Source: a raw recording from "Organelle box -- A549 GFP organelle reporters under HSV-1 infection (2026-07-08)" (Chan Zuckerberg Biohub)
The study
Live A549 human lung adenocarcinoma cells, each well carrying one GFP organelle marker, were left uninfected or infected with mCherry-tagged herpes simplex virus 1 at MOI 3 and imaged on a spinning-disk confocal every 3 h.

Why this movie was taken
It is one uninfected control field (well D2) of 18 for this marker, filmed alongside 32 infected fields for comparison. Nobody chose it for what it shows. Top left: GFP-TOMM20, mitochondrial outer membrane, a maximum projection that may not span the whole cell depth. Top right: label-free phase, one plane. Bottom left: the virus's mCherry channel, one plane; no virus was added here. Bottom right: Hoechst (DNA), one plane. Seven frames, at 0, 3, 6, 9, 12, 15 and 18 h after virus was added to the infected wells; 0.351 µm per pixel. Fluorescence is shown with gamma 0.7 and fixed contrast, and the brightest parts can saturate. Bleaching, drift and focus are uncorrected. Cells can move, divide or detach unseen between frames.

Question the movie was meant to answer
Without virus, what happens over 18 h to the mitochondrial marker, the nuclei, and the number and shape of the cells?

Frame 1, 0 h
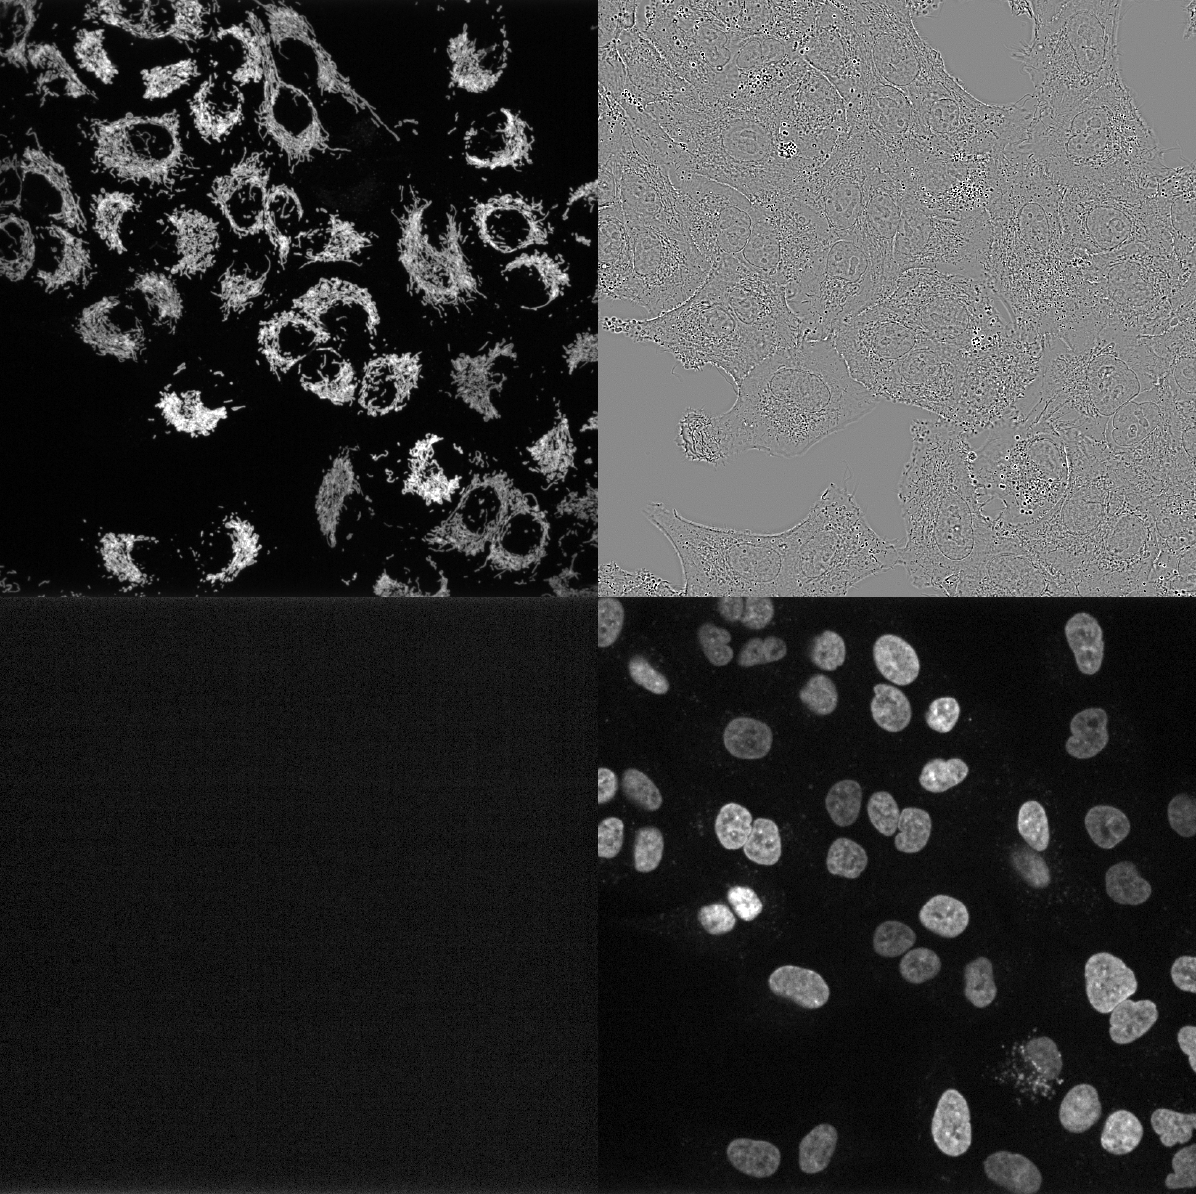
These A549 cells are a lung epithelial cancer line growing as a patchy, nearly confluent sheet. GFP-TOMM20, part of the import complex in the mitochondrial outer membrane, outlines mitochondria that, in cells generally, move on microtubules and continually fuse and divide. Network shape therefore reflects the balance of those processes and the cell's health, but TOMM20 does not report membrane potential. HSV-1 can reorganise mitochondria and nuclei, so this uninfected well tests what growth, migration and repeated imaging do on their own.

At the start, most cells look healthy and in interphase. They are flat and spread, with thin lamellae bordering open substrate, and their Hoechst-stained nuclei are mostly smooth ovals with dark nucleolar areas. Mitochondria form dense threads around the nucleus, as rings in some cells and one-sided crescents in others, probably gathered near the microtubule-organising centre. TOMM20 brightness differs between cells, perhaps through expression or cell thickness. I see no clear mitotic figure, though a close pair of small, bright nuclei could be recent daughters. One granule-filled cell has Hoechst-positive specks around a dim nucleus, possibly dye in lysosomes, engulfed debris or early damage. The viral mCherry channel shows only background, as expected.

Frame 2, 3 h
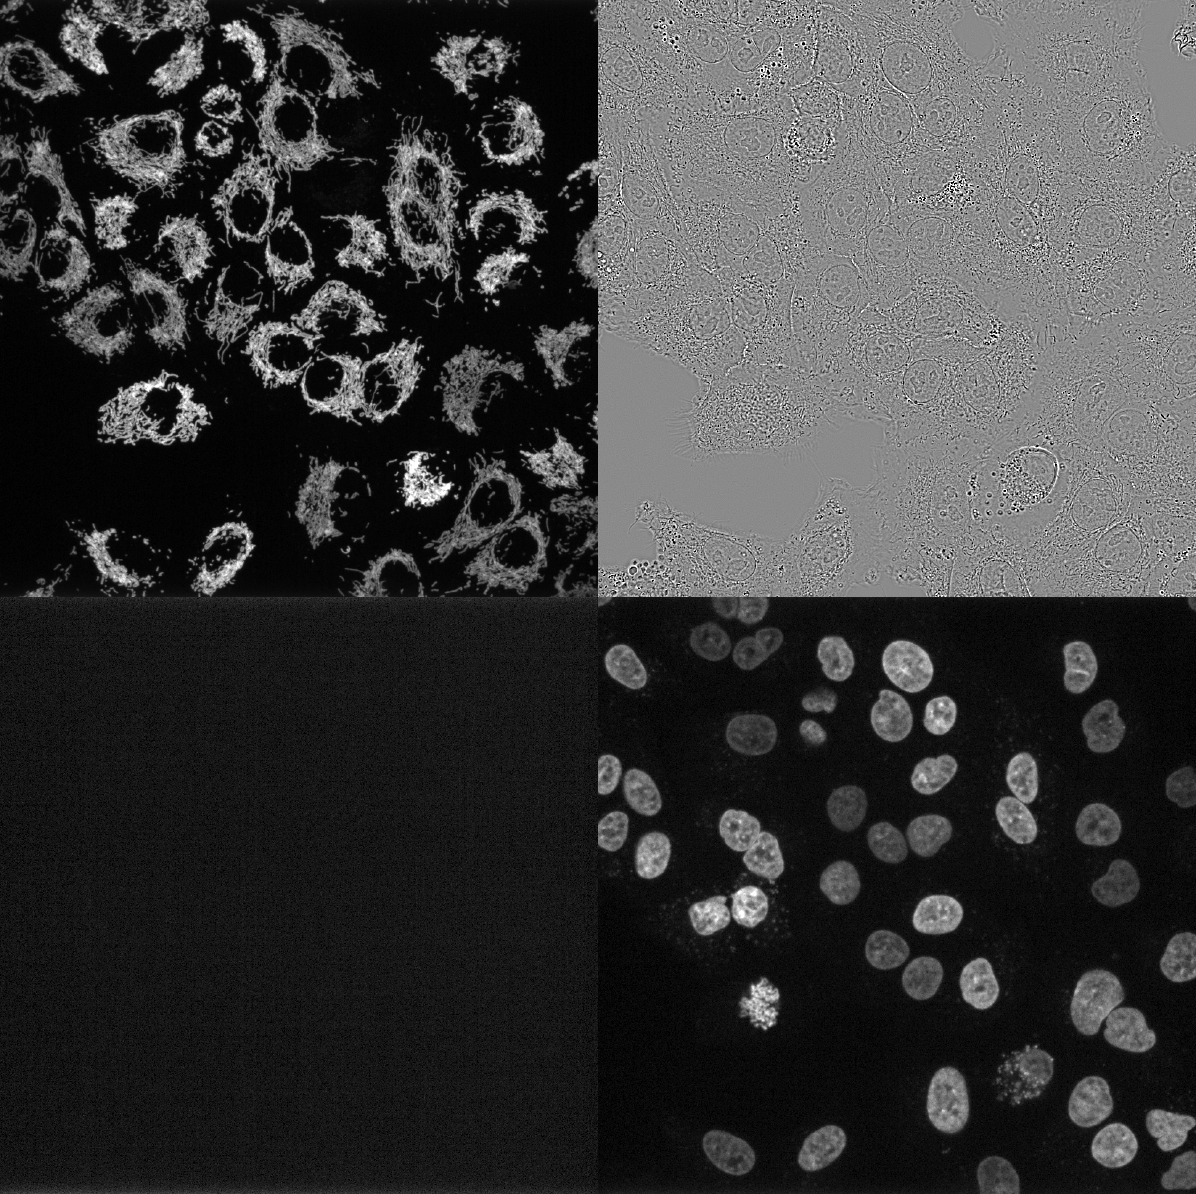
The sheet is cycling normally, and two cells show mitosis at different stages. The flat cell at the edge of the open space has condensed its chromatin into a knot of short, bright clumps, and phase no longer resolves a nuclear outline, so it is probably in prometaphase. It has drawn in its lamella, leaving fine retraction fibres on the substrate, and its one-sided mitochondrial cap has spread into a network around the chromosomes. Further into the sheet, one cell appears to have divided between frames: two small nuclei replace one, each ringed by its own mitochondria, so both daughters inherited a share.

The close pair seen at 0 h now has larger nuclei, supporting the idea that they were recent daughters. Neighbours have spread, nearly closing the gap at the top edge. The granule-filled cell has drawn in to a sharper, rounded border. Its granules stay small, about 1 µm, as at 0 h, and its mitochondria have packed into a smaller area, about 190 instead of 230 µm², only slightly brighter. Packing alone could explain that, so stress is possible but not shown. Elsewhere mitochondria remain threadlike, and mCherry stays at background.

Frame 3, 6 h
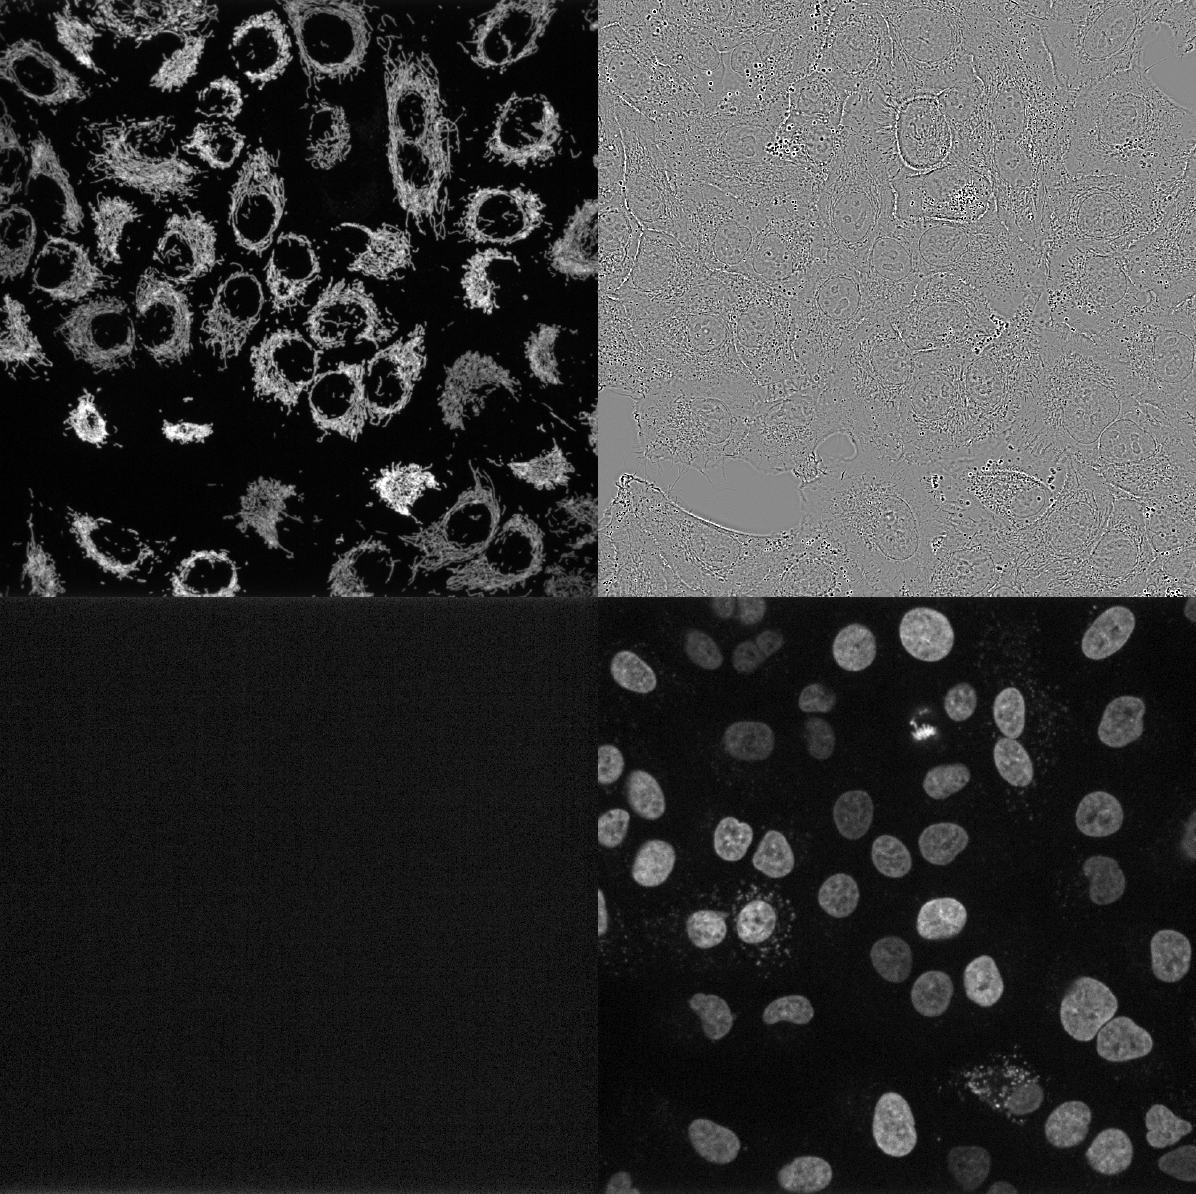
The edge cell that was condensing its chromosomes has finished mitosis: two smaller interphase nuclei, one bean-shaped, now sit where its chromatin knot was. Each daughter has inherited mitochondria, still packed into a small bright cluster. Both have already flattened in phase, so the network is probably lagging behind cell spreading. Together with a neighbour whose nucleus and mitochondria have moved toward the open area, they have reduced that gap to a small pocket.

Another cell is in mitosis, rounded with retraction fibres. Its chromatin is a bright plate with some pieces still off it, which suggests late prometaphase. The small daughters from 3 h have larger nuclei and looser mitochondrial networks.

The granule-filled cell has lengthened and kept its small granules, and its mitochondria have spread out again, to about 230 µm², though they stay bright, so its rounding was reversible. Similar Hoechst specks surround a few normal-looking nuclei, favouring trapped dye over early death. The mCherry channel is unchanged.

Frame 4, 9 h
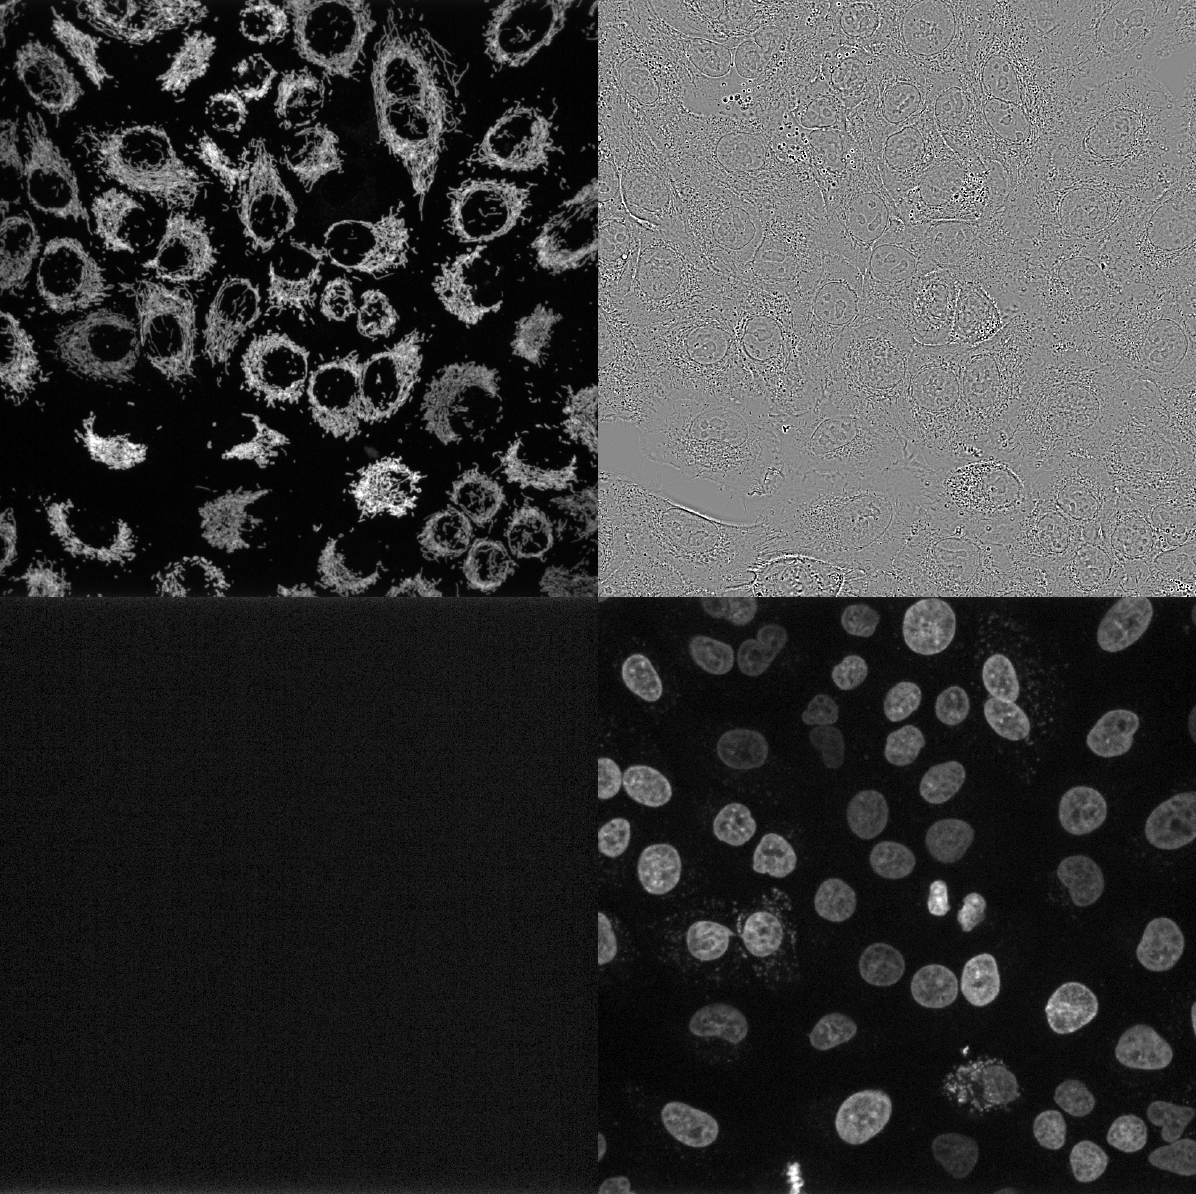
Proliferation is the dominant process here. Since 6 h, five mothers have each been replaced by two small nuclei. The late-prometaphase cell completed division, as did a cell near the top edge. In the lower right, two neighbours became a tight group of four, possibly because the mothers were sisters with similar cycle timing. In mid-sheet, the newest daughters still have compact, bright nuclei and a sharp boundary between them, so they have probably just left telophase.

Each daughter has its own mitochondria, many in a ring. At the bottom edge, a rounded cell has reached metaphase, with its chromosomes in an edge-on plate; its mitochondria look shorter and more scattered than at 6 h, fitting the CDK1/Drp1-driven fission known from other mitotic cells.

The earlier edge daughters have reopened their tight mitochondrial clusters into crescents, supporting a lag behind spreading. The granule-filled cell is rounder and sharply bordered again, yet its threadlike mitochondria cover more area than at 6 h, about 290 instead of 230 µm², so rounding alone is a poor guide to its health. mCherry stays at background.

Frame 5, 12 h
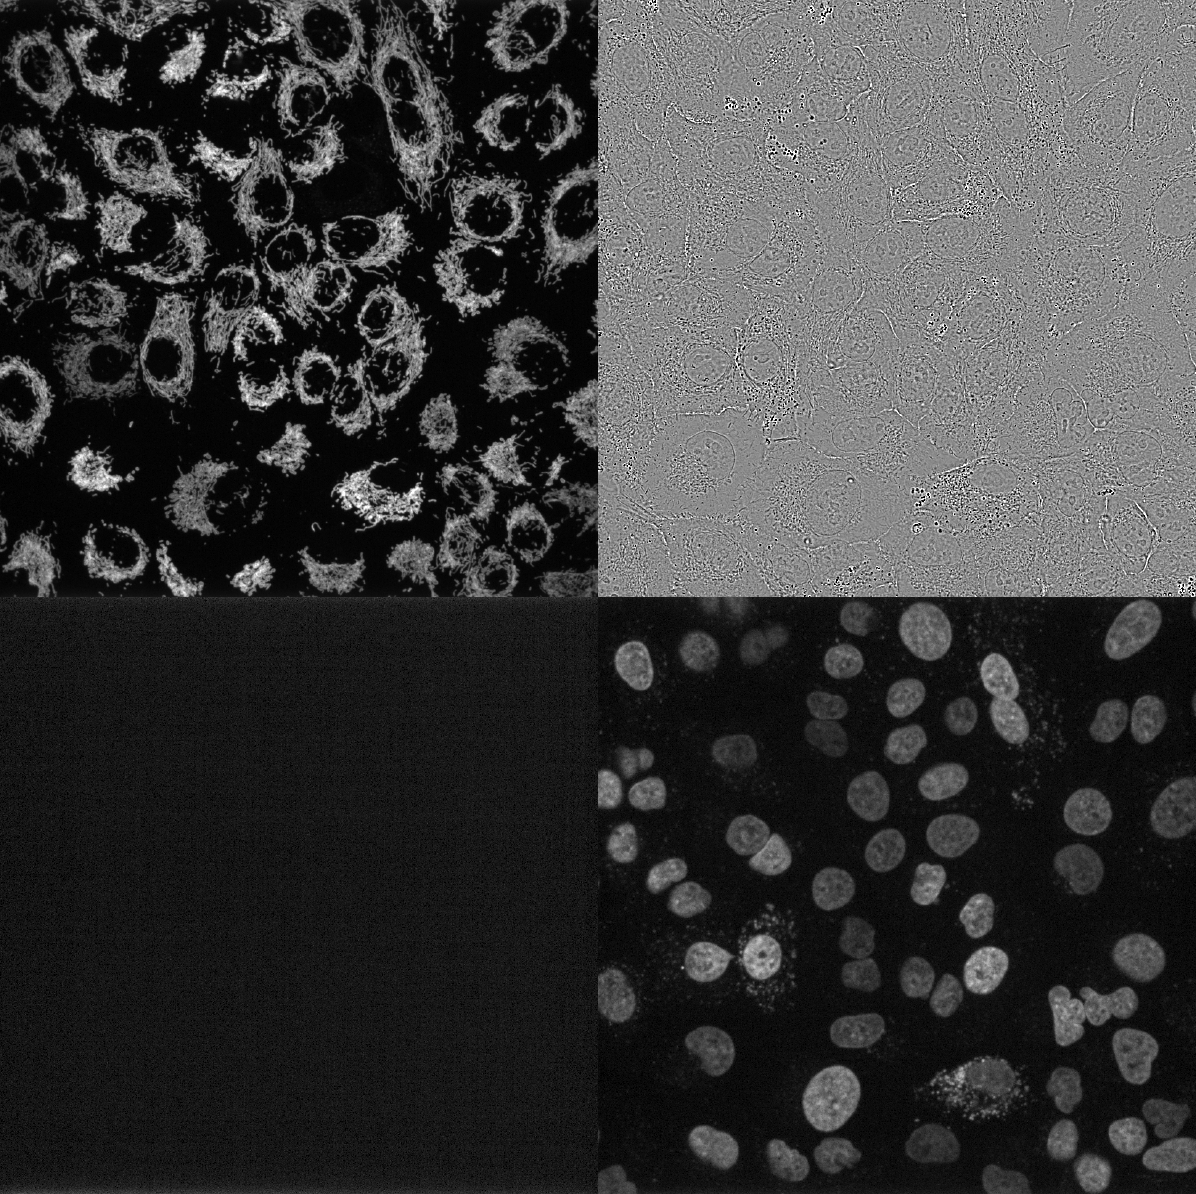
Division is now the main thing changing this sheet. At least seven mothers present at 9 h have been replaced by pairs of smaller nuclei, and no cell is clearly in mitosis at this moment. The bottom-edge metaphase cell is among those that completed division; its daughters have gathered the scattered mitochondria into one crescent and one compact cluster. In a new mid-sheet pair, mitochondria arc around the outer sides of the two nuclei, perhaps because each daughter's centrosome still lies away from its sister. The telophase daughters from 9 h have larger, less condensed nuclei and wider networks.

Not every division looks clean: one lower-right mother yielded strongly lobed nuclei, and a division near the left edge left one lobed nucleus, possibly from uneven nuclear reassembly or chromosome missegregation. In the pair with Hoechst specks, the probable sisters first seen at 0 h, one nucleus now tapers strongly toward its neighbour. A faint spur pointed the same way at 6 h and a clear one at 9 h, so a chromatin bridge is possible.

Thin lamellae now cover the open pocket, leaving no clearly bare substrate. The granule-filled cell has spread again with threadlike mitochondria, favouring fluctuation over progressive death. mCherry remains at background.

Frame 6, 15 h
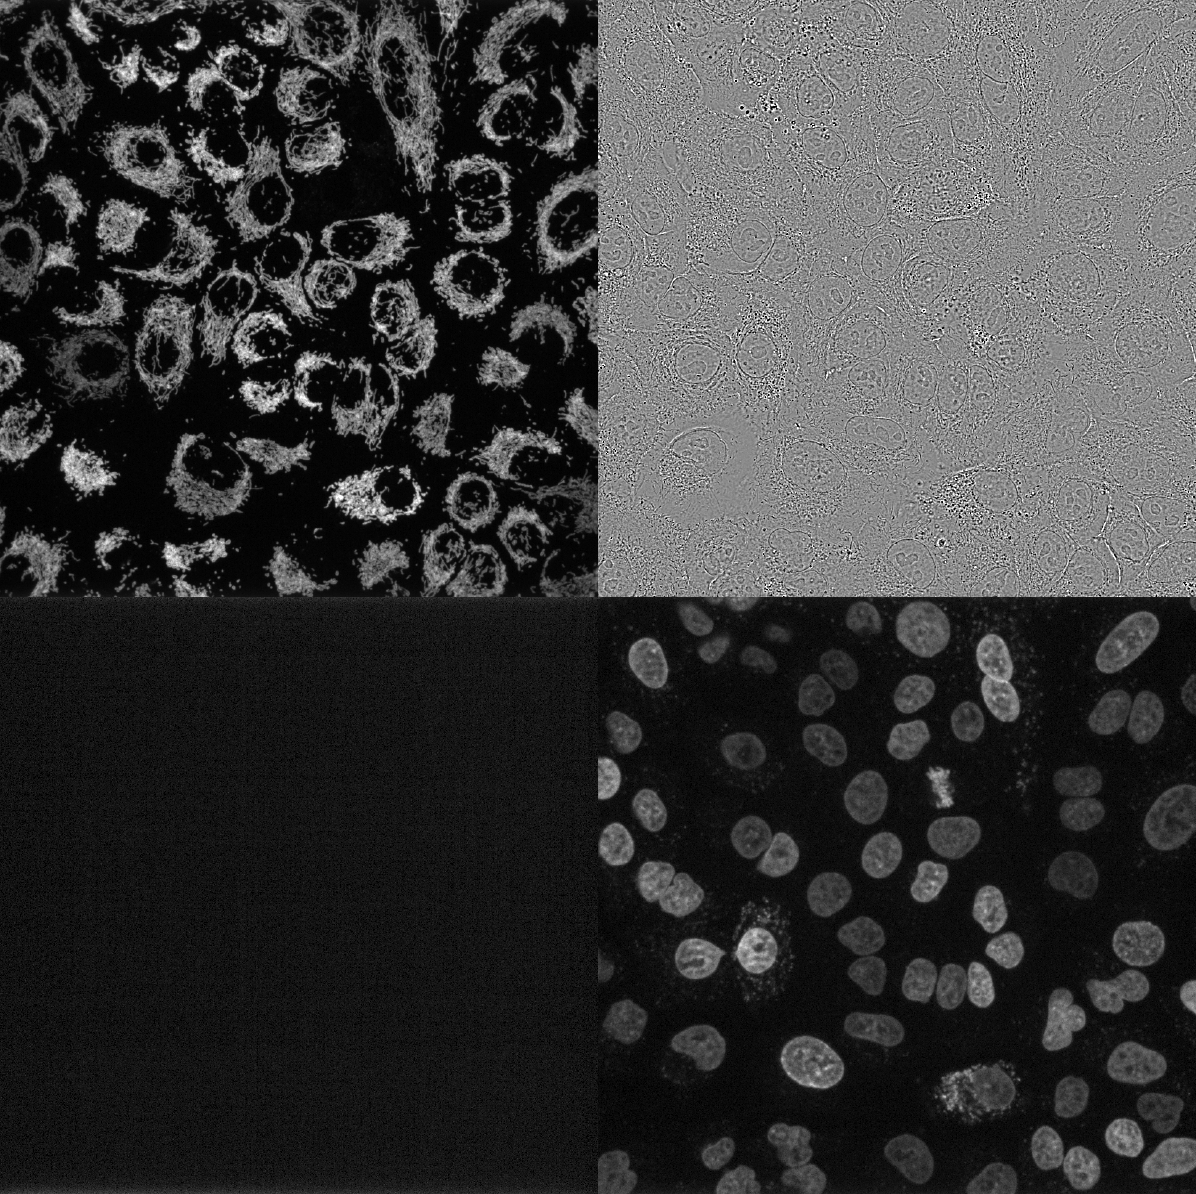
The sheet is still proliferating, though somewhat fewer divisions stand out than at 12 h. At least four mothers seem to have been replaced by pairs. On the right, one nucleus became two stacked ones, each with its own mitochondrial ring, and mid-sheet a bright nucleus gave two smaller ones beside an older sister pair. Near the top edge, a single nucleus has become two small ones, and its neighbour's bilobed nucleus has separated into two; each of the four has its own compact mitochondrial cluster, as expected soon after division. At the bottom edge, small nuclei, some lobed, probably mark another division. A further cell has gone from an oval interphase nucleus to a ragged metaphase plate. It carries almost no GFP-TOMM20, as it did before mitosis, so its mitochondria cannot be read; low reporter expression is likelier than organelle loss.

The lower-right daughters keep their lobed nuclei, which argues against slow reassembly and for a lasting defect, possibly from missegregation. The tapered nucleus also still points at its neighbour, consistent with a persistent bridge, although no continuous strand is resolved.

The granule-filled cell remains spread. Its Hoechst specks now lie mostly to one side, among the mitochondria, and its nuclear outline is clearer, suggesting rearranged vesicles rather than death. Mitochondria elsewhere stay threadlike, and mCherry remains at background.

